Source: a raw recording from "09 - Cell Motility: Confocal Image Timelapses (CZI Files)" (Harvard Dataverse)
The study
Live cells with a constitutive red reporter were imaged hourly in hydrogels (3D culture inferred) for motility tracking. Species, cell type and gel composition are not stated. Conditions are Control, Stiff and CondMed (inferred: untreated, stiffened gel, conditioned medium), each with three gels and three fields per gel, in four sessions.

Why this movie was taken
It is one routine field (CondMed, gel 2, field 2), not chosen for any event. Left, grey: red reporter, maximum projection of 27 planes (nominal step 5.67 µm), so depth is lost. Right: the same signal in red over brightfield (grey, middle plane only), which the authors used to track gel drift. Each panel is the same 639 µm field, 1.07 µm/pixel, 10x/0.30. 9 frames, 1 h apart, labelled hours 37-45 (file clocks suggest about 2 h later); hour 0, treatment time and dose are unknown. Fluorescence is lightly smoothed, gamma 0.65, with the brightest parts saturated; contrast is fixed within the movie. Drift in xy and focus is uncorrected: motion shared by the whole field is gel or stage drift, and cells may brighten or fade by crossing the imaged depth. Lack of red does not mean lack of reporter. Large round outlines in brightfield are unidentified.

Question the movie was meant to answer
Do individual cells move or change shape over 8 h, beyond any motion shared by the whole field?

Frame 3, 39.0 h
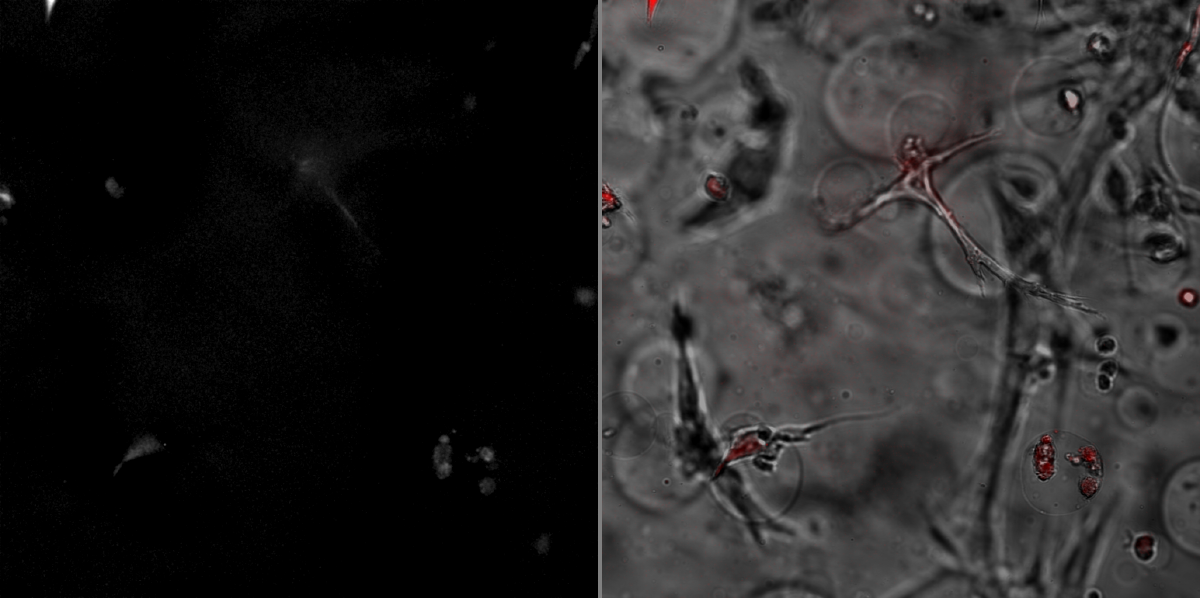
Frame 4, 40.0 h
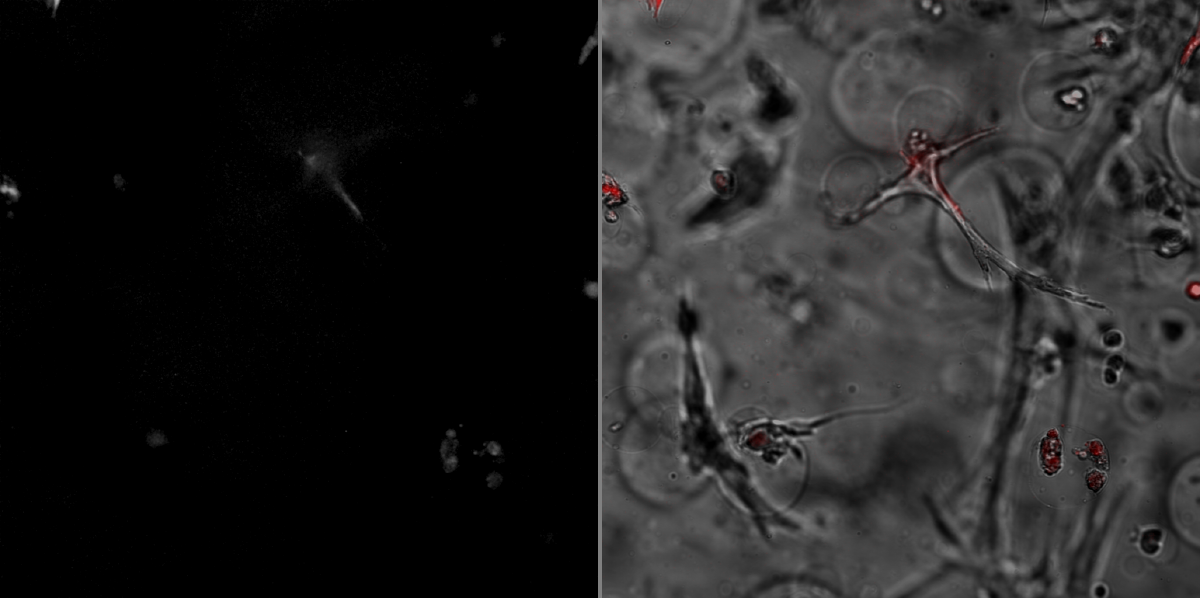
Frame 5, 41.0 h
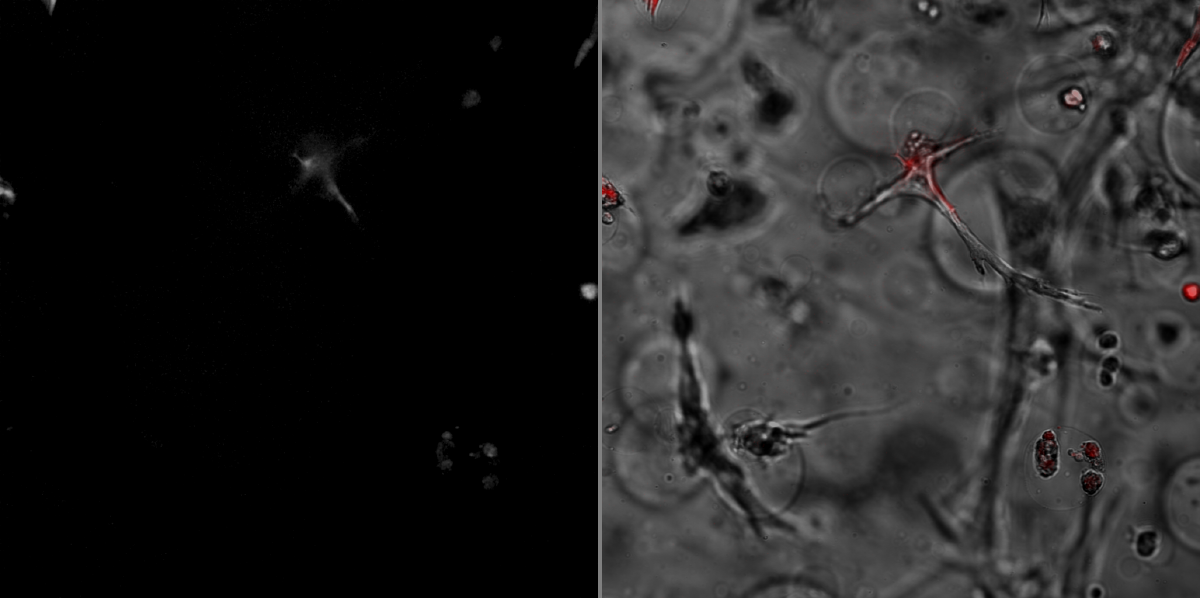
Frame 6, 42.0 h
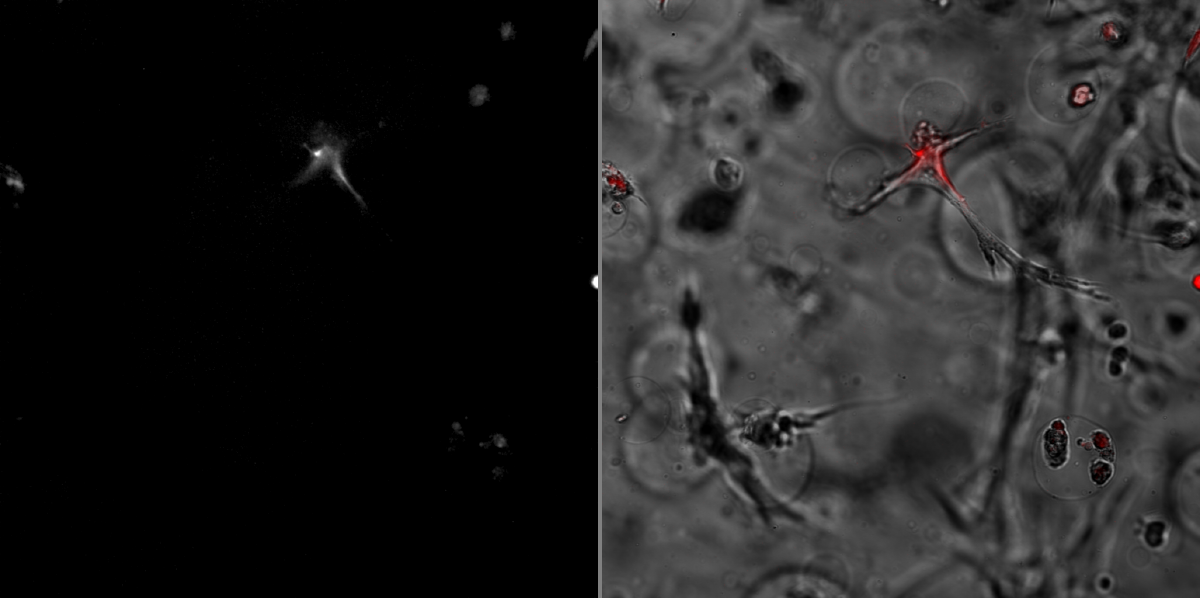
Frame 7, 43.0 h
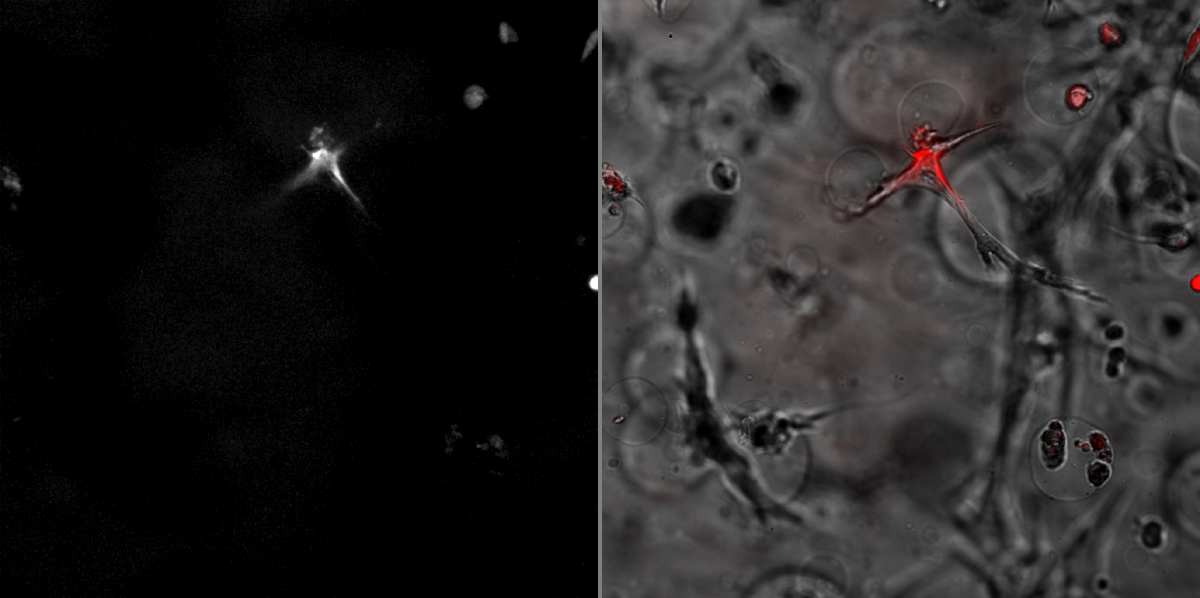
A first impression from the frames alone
A spread body separates from its neighbour and rounds up over about four hours. Seen: the body shortens from about 115 to 63 µm between 39 and 43 h, its centre moves about 60 µm while the nearby round cell holds place, and it then stays rounded without respreading. The link to the upper neighbour disappears around 41 h. Established knowledge: losing a tensioned attachment lets actomyosin contract a cell or cord. Inference: this could be a multicellular cord breaking, one cell detaching before death or division, or loss of the supporting matrix. The slow time course, with the largest step at 42 h, suggests progressive peeling more than a single elastic recoil.

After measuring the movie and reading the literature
Stretched dark mass lets go and balls up
One dark, angular mass in a gel, probably a clump of cells, released its upper right side, drew in over about four hours and became a compact ball; a larger mass in a second field of the same gel clearly did the same.

What is missing comes first. Brightfield has one plane per hour, and there are no nuclei, actin, force or inhibitor data, so cause and mechanism are untested. One further measurement went against my own first account: the lower-left end of the body was not drawn in but moved outward by about 27 um.

The observation itself holds for one body in this movie. Between 39 and 43 h an angular dark body shortens from 124 to 70 um, and the shortening appears at four thresholds. Its centre moves about 63 um, with the largest step at 41-42 h. The upper-right end travels about 81 um in nearly even hourly steps of 19, 24, 25 and 13 um, which supports progressive release better than one snap, though quick jumps within an hour cannot be excluded. The nearby round cell shows no trend. A straight bright rim shared with the upper neighbour fades at 40-41 h, but the grey level in the gap is unchanged, so a broken physical link is likely rather than shown.

Could the imaging produce this? The brightfield is neither projected nor averaged, so maximum projection cannot. Registration removes field drift. Tilt or defocus alone is unlikely, because the vacated ground clears and the body's shadow in the red haze also moves. Some movement in depth is likely, since the body darkens, and single-plane data cannot measure it.

The best reading is that a cohesive mass released its upper-right side and drew in. Because the other end advanced, it also slid, rolled or was pulled; contraction onto a fixed anchor is not supported. That it is a group of cells is inferred from size.

Of five other movies, one shows a clear second case: in field 3 of the same gel a larger mass peels at 43 h and is compact at 44 h. Field 1 is probable. Stiff gel 3 and Control gel 1 each hold a milder rounding, and CondMed gel 3 shows none. A census finds 4 newly compact bodies among about 16 in gel 2 and 0 among about 12 elsewhere, too few and too dependent to establish a gel effect. Non-uniform motion is higher in gel 2 than in the two fields compared, but it does not rise before the main event. Nothing here can be assigned to conditioned medium.

The record does not mention it, and no source paper was found. Aggregate compaction in gels over hours is already described, and rounding after partial loss of adhesion is established in single cells. This is an ordinary kind of event, real here, and of modest interest.

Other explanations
1. Gel 2 yields and its masses lose support: about 15% as main cause. For: 4 newly compact bodies among about 16 non-compact ones in three gel 2 fields, 0 among about 12 in the other three movies; subpixel non-affine motion 0.72-1.08 px/h in gel 2 against 0.14-0.37 in the CondMed gel 3 and Control fields. Against: the counts are a snapshot census without tracked identity and would give about p = 0.09, one-sided, even if bodies were independent, which they are not; the census missed the mild Stiff and Control cases; gel 2 motion is flat through the event in the main field and does not rise before it.
2. Active crawling or rolling of a cohesive mass towards the lower left, with rounding: about 10%. For: the leading end advances. Against: it also shortens by 40% or more, then nearly stops.
3. Tilt or defocus alone: about 5%. Against: cleared ground, moved shadow, nearby objects still sharp. Some z motion is likely.
4. Death or division rounding of one cell: about 5%. Against: size and hours-long course. Death of a cell group is not excluded.
5. Stage or gel drift: excluded; regions agree to a few px.

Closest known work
Nearest: PMC13768457 (opened, passages). Same: irregular MDA-MB-231 aggregates in a basement-membrane gel compact with falling area, shown over 8.2 h (9 of 9 spheroids with such aggregates). Different: no one-sided release is described in the passages read, and invasion followed.
PMC10165398 (opened, passages). Same: partial loss of adhesion leads to rounding, needing ROCK and actin. Different: single HeLa cells on a dish, enzyme-triggered, 15 min.
PMC12385777 (opened, passages). Same: microtissues on one tether contract more than on two (43.7% against 34.1%). Different: engineered tethers.
PMC6137025 (opened, passages). Same: cell clusters detach spontaneously as groups. Different: ovarian epithelial clusters, no retraction inside a gel in what was read.
Left as new: only the one-sided, hours-long release seen in this gel, in unidentified cells.

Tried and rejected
- My earlier statement that the lower-left tip held and was then drawn in: wrong, it advanced about 27 um.
- My earlier statement that Control had no such event: too strong, one body rounds mildly.
- Serial loss of two anchors: withdrawn, it rested on the tip.
- Drift as cause: rejected.
- Gel recoil around the body: a rightward shift of about 1-5 px, but central gel far away shifts likewise.
- Grey level in the gap: flat.
- Rise in gel motion before the event: not found.
- Change map across movies: flags the gel 2 collapses, but also a moved body in Control, and is swamped by drift in Stiff.
- Field 3 segmentation before 43 h fragments and is not used.

